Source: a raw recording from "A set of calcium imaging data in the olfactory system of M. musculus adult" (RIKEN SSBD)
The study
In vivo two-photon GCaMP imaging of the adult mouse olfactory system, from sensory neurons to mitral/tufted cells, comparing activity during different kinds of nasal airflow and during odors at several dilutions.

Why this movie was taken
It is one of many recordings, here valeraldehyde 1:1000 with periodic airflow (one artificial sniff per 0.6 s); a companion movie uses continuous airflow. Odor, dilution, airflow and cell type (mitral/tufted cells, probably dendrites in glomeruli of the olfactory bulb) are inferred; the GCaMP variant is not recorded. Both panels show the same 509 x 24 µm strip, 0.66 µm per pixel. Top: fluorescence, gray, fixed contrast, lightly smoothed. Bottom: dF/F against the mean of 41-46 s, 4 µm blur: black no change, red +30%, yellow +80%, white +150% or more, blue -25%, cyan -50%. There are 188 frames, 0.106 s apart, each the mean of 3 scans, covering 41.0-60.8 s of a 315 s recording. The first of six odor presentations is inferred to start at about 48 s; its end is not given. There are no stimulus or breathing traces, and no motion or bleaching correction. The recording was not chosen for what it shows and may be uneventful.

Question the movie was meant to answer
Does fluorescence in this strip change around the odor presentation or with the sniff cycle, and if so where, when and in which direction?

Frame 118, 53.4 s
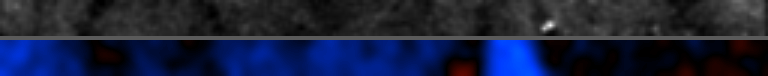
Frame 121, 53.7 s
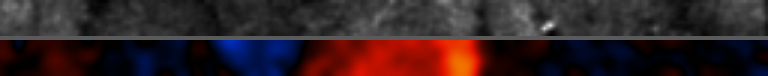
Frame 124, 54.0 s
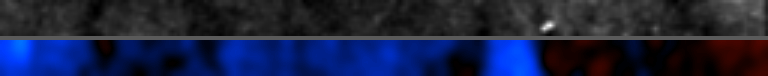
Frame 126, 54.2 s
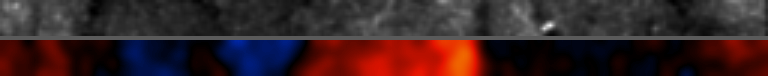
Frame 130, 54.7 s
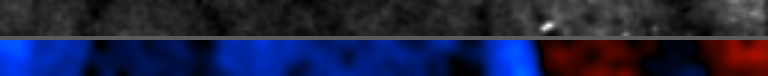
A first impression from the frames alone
Adjacent, similarly excited domains acquire opposite pulse gain after odor. Seen: both roughly double at 49.5 s. Afterwards the narrow zone peaks at 42-46% on each airflow pulse and returns near baseline between pulses, while the patch, across a thin dark border, reaches only baseline or less. The enhancement fades to 17-18% by the end as the patch recovers. Inference: the after-state is not fixed by the size of the previous calcium response. It could reflect residual odor at a high-affinity receptor, disinhibition or short-term potentiation. The companion recording described in the notes lacked the narrow-zone effect under continuous airflow, so pulsing seems necessary. If residual odor is the cause, that tissue acts as a sensitive odor-tail detector; if not, it would hold a short memory of the odor.

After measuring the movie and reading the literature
After odor, neighbouring strips follow airflow pulses differently
After one brief odor in one mouse's smell center, a strip of tissue about 20 micrometres wide responded up to twice as strongly to each air puff for about ten seconds while the patch beside it was damped for about three; leftover odor reaching a sensitive receptor type is a likely but untested reason.

What cannot be tested comes first. These files hold one odor presentation in one animal, without airflow or odor traces, and the only companion movie has no air pulses. Whether the effect recurs, and whether the air was clean, stays open.

What is seen is solid. Before odor, most of the left and centre of the strip brightens with each artificial sniff (period 0.599 s). After a short odor response (about 49.1-50.5 s) two neighbours across a thin dark border part ways. In the narrow zone, about 19 um wide, 16 of 16 later cycles exceed the largest of 13 pre-odor cycles. Its pulse amplitude doubles from 0.115 to 0.228 dF/F, then fades to 0.160; peaks go from 42-47% to 18-26%. The patch does the reverse, but briefly: 6 of 16 cycles are smaller than any before, its pulse size recovers with a time constant of 1.4 s and its mean with 3.3 s. Nothing moves, and the border's pulse is unchanged. Airflow did not simply get stronger, since the left region shows no enlarged cycles (0 of 16). Scan averaging, blur or excerpting could not give neighbours opposite signs.

The reader's wording needs narrowing. The zone crowns a graded rise across the centre. The patch is only one of several damped regions. 'Similarly excited' depends on the detector offset (110 and 92%, or 3.5 and 2.1). Under continuous flow the zone effect is weak rather than missing: +2.2%, above every pre-odor window, with a matching spatial profile.

The cause is inference. I favour residual odor at a sensitive glomerulus, at about 50%. The zone starts before the patch in 2 of 2 movies and stays high while the patch is already at zero, and its excess fades steadily. Single glomeruli respond to picomolar to nanomolar odor. Several measurements are lukewarm or contrary. Onset differences are about a frame. Half-fall times tie with the patch under continuous flow. L2 falls late without any enhancement. The 39 ms phase lead has a 95% range of 4-72 ms and is gone later. Relative modulation changes little (0.34 to 0.42), so a true gain change, about 25%, remains open. Disinhibition fits poorly because the patch recovers long before the zone.

The nearest paper I opened, PMC8059884, reports glutamate signals that return slowly after odor offset. What remains new is the opposite pulse size next door. The afterimage paper and the likely source paper could not be read, so even that may be known. The other five presentations, lower dilutions and a separate clean-air line would decide.

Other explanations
1. Persistent excitation or a gain change in the bulb (persistent firing, short-term facilitation), about 25%. For: near-multiplicative change; odor-evoked persistent discharge of mitral cells is known to me here only as a cited title. Against: weak under continuous flow; weak evidence of an early phase lead.

2. Disinhibition of the zone because the patch and mid region are suppressed, about 12%. For: simultaneous and opposite. Against: patch pulse size recovers with tau 1.4 s and its mean with 3.3 s while the zone stays raised through cycle 16 of 16; under continuous flow mid (-14%) and patch (-10%) are suppressed with little zone rise.

3. Prolonged firing or sensitised airflow response in the receptor cells of that channel, about 10%. Not separable from residual odor here.

4. Artefact, about 3%. No shift or repeats; border pulse size stays flat; linearised gray values agree (zone 10th-90th percentile 71-142 before, 108-251 after; patch 146-309 and 104-195). Averaging 3 scans gives about 5.7 frames per sniff, which makes single peaks vary but affects zone and patch equally and cannot create opposite signs. The 4 um blur could mix neighbours, which would weaken the contrast, not create it. Choice of baseline and detector offset changes the dF/F sizes, not the pre/post direction. The excerpt shows only the first of six presentations, so repeatability cannot be judged.

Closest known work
Nearest opened: PMC8059884 (passages read). Glutamate input onto mitral/tufted dendrites varies between glomeruli and odorants, including 'prolonged increases that returned slowly to baseline after odorant offset'. Same: channel-specific slow offset. Left as new: the opposite change of airflow-pulse size in two adjacent compartments (in the passages read).

PMC3761593, Patterson 2013, odor afterimage (could not be opened; title): by title, bulb representations persist after odor. May cover this; not read.

Matsumoto 2009, odor-induced persistent discharge of mitral cells (citation only; not read).

PMC6597857 (passages read): artificial inhalation and two-photon imaging; mitral excitation can outlast receptor input, and clean-air inhalation can suppress. Differs: single-inhalation time scale.

PMC9352350 (passages read): single glomeruli respond at picomolar to nanomolar odor, aldehydes included. No off kinetics found.

PMC6397952 (passages read): mitral/tufted spiking depends on the previous sniff's concentration. Differs: one-sniff memory.

PMC4585128 (passages read): minutes of habituation after 30 s of odor. Differs: decrease only, to odor pulses.

PMC3578271 (passages read): OFF and inhibited juxtaglomerular cells. Differs: cell type, no pulse size.

PMC3610170 (passages read): in awake mice, sniff bursts at odor offset can give apparent responses. Differs: here airflow is imposed, and the left region's pulses are not enlarged (0 of 16).

PMC7378796 (passages read): sniff-locked mitral/tufted and receptor-cell signals.

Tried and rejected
Motion: zero shift with a working positive control. Repeated frames: none. Saturation: patch only, during odor only. Colour-scale artefact: same directions in linearised gray. General stronger airflow after odor: rejected, left region 0 of 16 enlarged cycles. Exponential fit of zone decay: undetermined (29±52 s). Phase lead as proof of residual odor: rejected as proof, 95% range 4-72 ms and absent later. 'Latest offset' as proof: dropped, depends on threshold and ties with the patch at half-fall under continuous flow. 'Effect absent under continuous flow': revised to about tenfold weaker, same sign.

